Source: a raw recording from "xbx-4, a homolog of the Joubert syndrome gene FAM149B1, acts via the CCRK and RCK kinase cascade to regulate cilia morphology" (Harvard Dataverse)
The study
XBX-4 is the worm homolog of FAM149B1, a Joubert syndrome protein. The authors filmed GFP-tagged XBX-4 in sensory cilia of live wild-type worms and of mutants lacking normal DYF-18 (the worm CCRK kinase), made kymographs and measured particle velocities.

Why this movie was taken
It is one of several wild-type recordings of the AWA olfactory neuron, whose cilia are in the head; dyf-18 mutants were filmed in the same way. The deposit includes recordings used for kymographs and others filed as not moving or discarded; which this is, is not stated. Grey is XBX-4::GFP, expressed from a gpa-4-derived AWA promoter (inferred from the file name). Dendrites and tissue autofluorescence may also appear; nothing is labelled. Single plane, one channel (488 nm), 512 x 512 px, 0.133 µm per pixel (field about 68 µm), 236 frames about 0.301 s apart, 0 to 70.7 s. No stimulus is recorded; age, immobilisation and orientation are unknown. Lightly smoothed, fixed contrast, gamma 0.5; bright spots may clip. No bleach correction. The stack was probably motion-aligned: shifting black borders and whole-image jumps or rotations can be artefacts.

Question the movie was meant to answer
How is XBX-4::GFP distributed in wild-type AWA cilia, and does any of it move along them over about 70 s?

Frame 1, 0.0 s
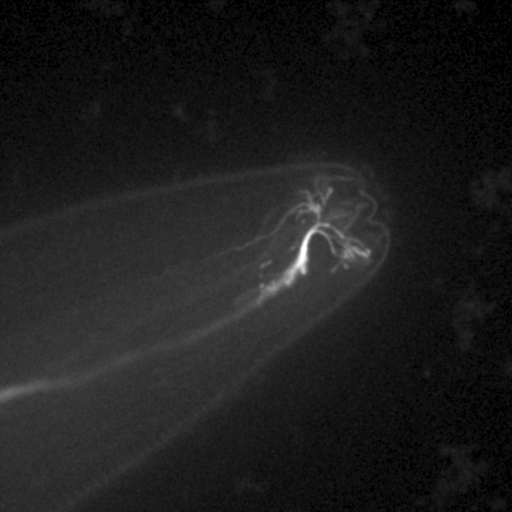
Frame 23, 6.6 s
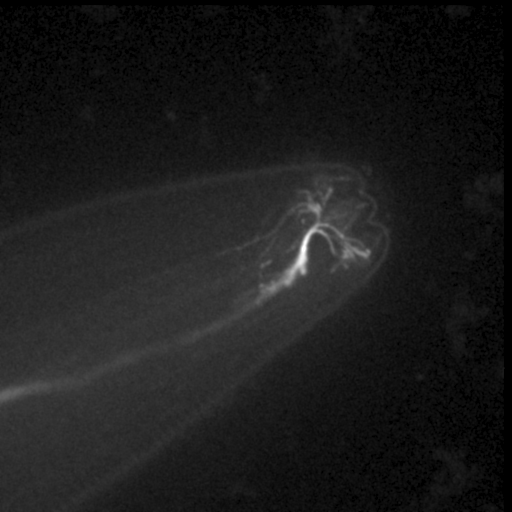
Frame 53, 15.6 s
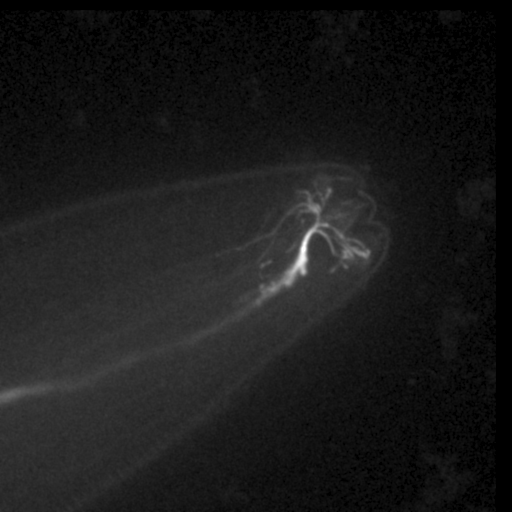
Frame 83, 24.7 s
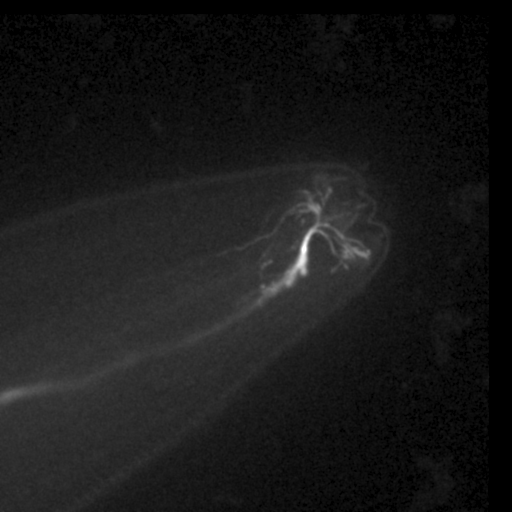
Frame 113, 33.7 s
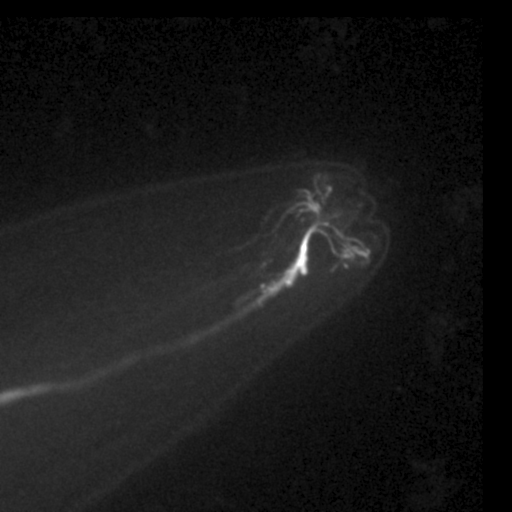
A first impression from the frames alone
XBX-4 moves in faint outward packets that become undetectable at the fork. Earlier notes record about 16 outward XBX-4 packets in 44 s of steady focus, roughly one every 2 to 3 s. Their median speed is near 0.75 µm/s, and no inward movement rises above noise. The arch strands beyond the fork are in focus for much of that time yet show no directed movement. The speed fits anterograde IFT from other worm cilia. Loss at the fork could mean splitting of packets among branches, unloading, or a change of carrier (inference). It resembles the rarity of OSM-6 movement in thin AWA branches (PMC11593760), so XBX-4 may follow IFT trains to the same limit. The contact sheets are too sparse to show this movement; the evidence is the frame-by-frame notes.

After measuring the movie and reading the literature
Cilium cargo packets fade where the cilium branches
In one worm smell neuron, 11-12 packets of the Joubert-syndrome-related protein XBX-4 were seen travelling outward along the last 2 µm of the cilium's trunk and fading gradually across the fork; spreading among thin branches could be enough to hide them, so nothing shows that they stop there.

Tests first. No IFT marker, kinesin mutant or blinded scoring was available, and the fade at the fork could be examined in only one movie of one cilium. Clear directed movement appeared in 1 of 4 wild-type movies and 1 of 2 dyf-18 movies.

The AWA cilium begins as one stalk and breaks into a tree of thin branches. The first reader proposed that XBX-4 travels outward along the stalk in faint packets that vanish at the fork.

The movement is real here. Kymographs show repeated outward streaks in the last 2 µm before the fork. Outward power exceeds inward power (index 0.45 +- 0.06), persists without my added alignment (0.32), and is absent beside the cilium and in shuffled frames. The stack is a single plane, lightly smoothed, 8-bit and clipped in the brightest trunk. Smoothing and registration do not create directionality, but clipping hides where movement starts and haze may weaken it in branches. Speeds cluster near 0.7-0.9 µm/s, as expected for anterograde IFT. I count 11-12 outward tracks in 53 s against 2-5 inward hits, fewer than claimed.

'Undetectable at the fork' should read 'fading across the fork'. Amplitude begins to fall about 1.5 µm before it, is about a third of maximum at it, and is lost 1.5-1.9 µm beyond it on both arch strands. A few isolated outward hits farther out are uncorrected for multiple windows. Injection shows that a strand packet must carry about a quarter of a trunk packet to be seen: whole packets entering one observed strand are excluded; small shares are not. Electron microscopy supplies a reason for dilution, since the nine microtubules divide irregularly among up to 80 branches after a 1.2 µm ordered segment (PMC3965213). Against pure dilution, the moving fraction also falls, from 3.1% to 1-2%.

In dyf-18_020, packets run about 15 µm round a loop-like cilium, accelerating from 0.5 to 1.2 µm/s, so XBX-4 need not leave the track after 2 µm in that mutant. It is one cilium, and dyf-18_021 does not repeat it. Other wild types are weak (080), marginal (071) or negative (061).

The record says the authors made AWA kymographs and measured XBX-4 velocities; their paper could not be opened. The nearest opened paper reports OSM-6 moving in the AWA primary stalk and very rarely in thin branches (PMC11593760). What remains is a single-movie extension of that limit to XBX-4. Dilution is the favoured cause; unloading, optical loss and speed dispersion remain open.

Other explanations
1. Unloading, turnaround or carrier change near the end of the middle segment (about 20%). For: moving fraction falls. Against: dilution nearly suffices; no inward excess, though inward detection is weak; dyf-18_020 packets continue.
2. Optical loss: strands leaving focus, or out-of-focus haze diluting contrast (about 15% as main cause). Against: strands look sharp in frames 1-173. For: frame 199 shows a focus shift removes them; single plane.
3. Speed dispersion destroying coherence (about 10%). For: best speed rises along the trunk by one estimator; dyf-18_020 goes from 0.5 to 1.2 µm/s. My event-triggered correlation lost coherence after about 1 µm, even before the fork's far side.
4. Alignment jitter, smoothing, display scaling as the source of the streaks (<3%). Against: off-axis, shuffle and no-registration controls.
5. Whole packets entering one observed strand: against injection. An even three-way split of full-size packets: marginally excluded; of the fork-level packet: not excluded.

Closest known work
Nearest, opened: PMC11593760. Endogenous OSM-6::split-GFP moves 'only within the primary stalk and very rarely within the thin branches' of AWA; IFT analysed only in the proximal stalk. Same: neuron, stalk-limited visible movement. Differs: IFT-B protein, not XBX-4; no amplitude profile or detection limit in the passages read. Left as new: XBX-4 showing the same visible limit in one cilium, with a gradual fade and a measured detection limit.
PMC3965213 (opened): EM of AWA branches; structural basis, no movement.
Maurya 2019 (PMC6482063, tried, not open): AWA branching and CCRK/MAK; unread.
PMC13126320 (opened): xbx-4 behaviour; no transport in the passages read.
PMC11043347, PMC9300729 (abstracts only): IFT and OCR-2 dynamics in chemosensory cilia.

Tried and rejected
Needed tests that could not be run: second-colour IFT protein, kinesin-2 mutant, blinded scoring, raw (unsmoothed, unclipped) stack, branch-matched dyf-18 cilia. Run: direction-split kymographs on trunk, two arch strands and dorsal branch; off-axis, shuffle and no-registration controls; injection; five other movies.
Rejected: jitter as source of the streaks; a whole packet continuing along one observed strand; one packet per 2-3 s (11-12 in 53 s). Uninformative: event-triggered correlation against one trunk reference. First registration attempt failed on a library argument. Frames after 192 excluded for the focus excursion at 59-62 s. Start of movement not interpreted because of clipping.

